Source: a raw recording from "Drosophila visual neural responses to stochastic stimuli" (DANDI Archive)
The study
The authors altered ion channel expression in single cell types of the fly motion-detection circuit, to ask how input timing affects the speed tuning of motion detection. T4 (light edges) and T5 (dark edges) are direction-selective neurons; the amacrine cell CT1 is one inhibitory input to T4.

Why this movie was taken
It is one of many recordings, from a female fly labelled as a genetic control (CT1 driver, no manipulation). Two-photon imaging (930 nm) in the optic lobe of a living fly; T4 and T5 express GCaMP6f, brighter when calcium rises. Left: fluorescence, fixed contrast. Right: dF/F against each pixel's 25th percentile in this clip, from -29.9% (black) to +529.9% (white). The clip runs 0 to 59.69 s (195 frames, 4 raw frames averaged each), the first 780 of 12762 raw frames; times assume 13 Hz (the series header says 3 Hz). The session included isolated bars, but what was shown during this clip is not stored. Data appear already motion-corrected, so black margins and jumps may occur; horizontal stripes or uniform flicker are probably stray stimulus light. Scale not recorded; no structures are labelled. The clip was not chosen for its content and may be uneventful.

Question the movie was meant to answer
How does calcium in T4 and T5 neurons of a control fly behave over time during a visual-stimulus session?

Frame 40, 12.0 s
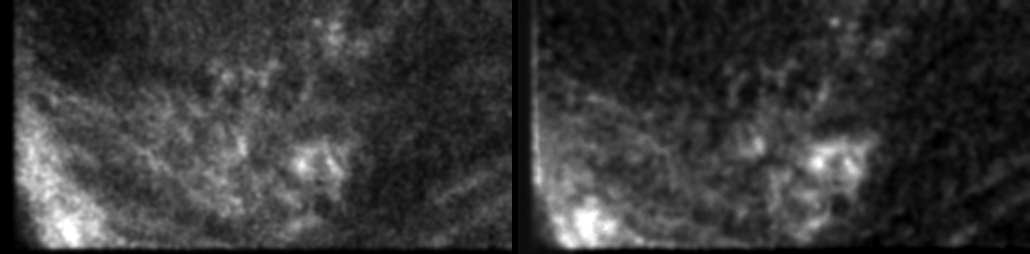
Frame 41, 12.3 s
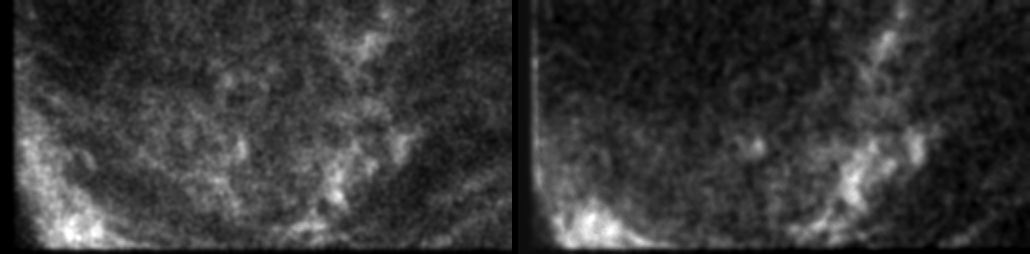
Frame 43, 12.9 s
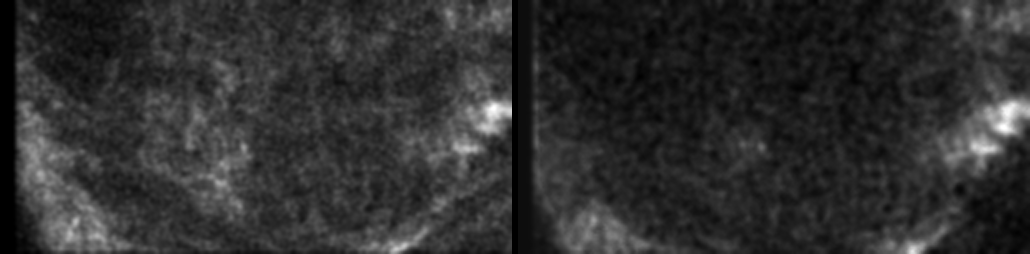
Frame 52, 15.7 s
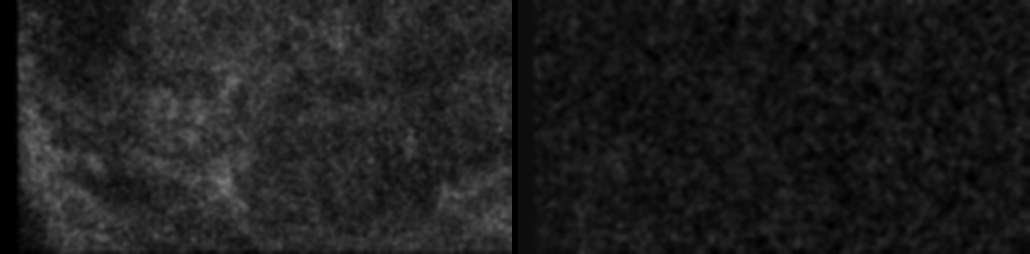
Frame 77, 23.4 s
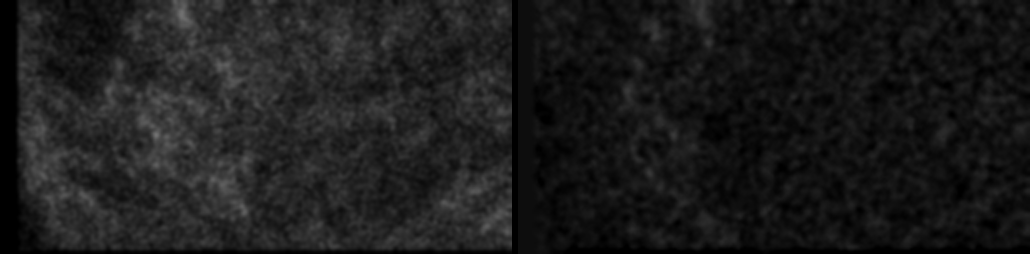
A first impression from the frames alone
Outward and inward sweeps seem to use different, interleaved tracks of T4/T5 processes, as adjacent direction-specific layers would. Seen: at the outer margin, the main outward group (12.9 s) and the main inward group (33.2-33.5 s) are roughly parallel oblique bands, but the inward one lies clearly higher, by roughly a tenth of the image width judged by eye. The notes put tissue shifts near one percent. The inward band also falls between the two outward groups, the upper patches and the main cluster. The weak inward event at 45.8 s returns to nearly the same forked process as the strong inward one at 33.5 s. Established: T4/T5 axons end in four direction-specific lobula plate layers. Inference: the plane may cut several of these layers, with each process answering mainly one direction. The notes treat the sweeps as one map crossed in opposite orders and leave direction selectivity untested; this is a within-clip handle on it. Layering itself is expected, but nothing in this recording was labelled.

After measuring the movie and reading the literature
Opposite sweeps light different strips of motion-detector processes
In one fly's motion-detecting neurons, activity sweeping one way across the image lit one strip of nerve processes and activity sweeping the other way lit a neighbouring parallel strip, as the known direction-specific layers of this brain region would predict.

T4 and T5 axons end in four stacked layers of the fly's lobula plate, each preferring one direction of motion (PMC5582866). A plane cutting two layers should show neighbouring strips, one for each direction. The first reader suspected that this clip does.

What cannot be tested comes first. No stimulus log, contrast polarity, layer marker or scale is available, so layer identity and stimulus direction are inferred.

The observation itself holds. After registration (largest residual shift 2.8 display pixels), the 12 s event runs outward and the 33 s event inward, with R2 of 0.89 and 0.93. In 12 of 12 columns of the outer part the inward strip is higher, by 31 to 64 pixels. At x=480 the outward strip reaches dF/F of 3.8 in its own sweep and 0.6 in the other; the inward strip 5.1 and 1.1. The maps correlate at -0.32 in place and 0.77 after a 40 pixel shift, while the weak inward event at 45.8 s returns to the inward strip (0.67 unshifted). Averaging four consecutive raw frames leaves no gaps and there is no depth projection, so processing should not create the split.

The split is incomplete. Toward the middle the strips overlap, the order reverses in one of 18 columns, and about a third of strongly responding pixels on the right show little preference; the lower-left area answers both sweeps.

Other flies give support, with exceptions. Similar epochs occur at about the same frames in all six movies. Same-direction maps overlap more on average than opposite ones in 6 of 6, but by stricter criteria (expected wave signs, and both same-direction pairs beating all opposite pairs) only 4 of 6 pass. other3 fails on wave direction and other5 on overlap. In other6, two additional epochs fitted as outward match the inward maps, which is unexplained. The windows were chosen after looking at the data, and no null distribution was run. Strips are plain by eye in two movies.

Direction-specific terminal layers remain the best explanation, at about 78%. Different stimulus elevations (9%) or contrast polarity (8%) remain possible. More than two alternating groups are seen, which needs a curved cut, more layers or another neuropil.

Nothing here is new in principle. Direction-specific sublayers were imaged in T4/T5 terminals with gratings (PMC5047565), and layers with opposite tuning with moving edges (PMC8769539). The source paper could not be opened, so whether it shows such maps is unknown. The finding is a sound check that this recording resolves direction-linked strips, of ordinary interest.

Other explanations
1. Contrast polarity (ON lighting T4, OFF lighting T5 in different neuropils), about 8%. Against: T4 and T5 of a given direction share a lobula plate layer (PMC5582866). The repeats do not settle it, since their polarity is unknown.
2. Sweeps at different elevations lighting neighbouring retinotopic rows, about 9%. For: stimulus geometry is not stored. Against: groups of the two directions alternate, rather than showing a single shift.
3. Tissue shift or focal change, about 2%. Against: shifts up to 2.8 px against an offset of 31-64 px, and the inward strip returns in place 12 s later. Axial motion was not measured.
4. Processing, about 1%. There is no depth projection. The 4-frame average is continuous, so it cannot skip parts of a sweep, but it blurs timing; peak maps over time widen tracks and would tend to merge rather than split them. Excerpting means only the first 780 of 12762 raw frames were seen, so repeats within this fly are few.
5. Something else: about 2%.

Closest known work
Nearest opened: PMC5047565 (passages read): two-photon calcium imaging of T4/T5 terminals; gratings in four cardinal directions activate specific lobula plate sublayers. Same: direction-specific footprints. Differs: known gratings, against unlogged sweeps here.
PMC8769539 (passages read): GCaMP6f in T4/T5 terminals, moving ON and OFF edges; layers A and B carry opposite horizontal tuning, C and D vertical. Same: indicator, cells, layers, retinotopy. Differs: single-unit tuning over eight directions.
PMC5582866 (passages read): assigns the four directions to layers 1-4, citing Maisak et al. 2013.
PMC3830704 (Maisak et al. 2013): tried, not in the collection, not read.
Left as new: nothing in principle; only this recording's example.

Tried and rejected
- Drift or misregistration as the cause: rejected.
- One map simply crossed in opposite orders: rejected for the outer half (zero-shift correlation -0.32); not rejected in the lower-left area, where the same pixels answer both sweeps.
- Automatic sweep search: mixed in stationary events and edge artefacts, and raised the other6 counterexample, which stands unresolved.
- Epochs A and G repeat each other (r 0.42-0.86 in six flies) and were left out of the direction pairs. In main they mostly match none of the four.
- other4 has frame shifts up to 78 px; it was cropped, and residual artefacts are possible.
- Not run: a shift or permutation null for the same-minus-opposite difference.

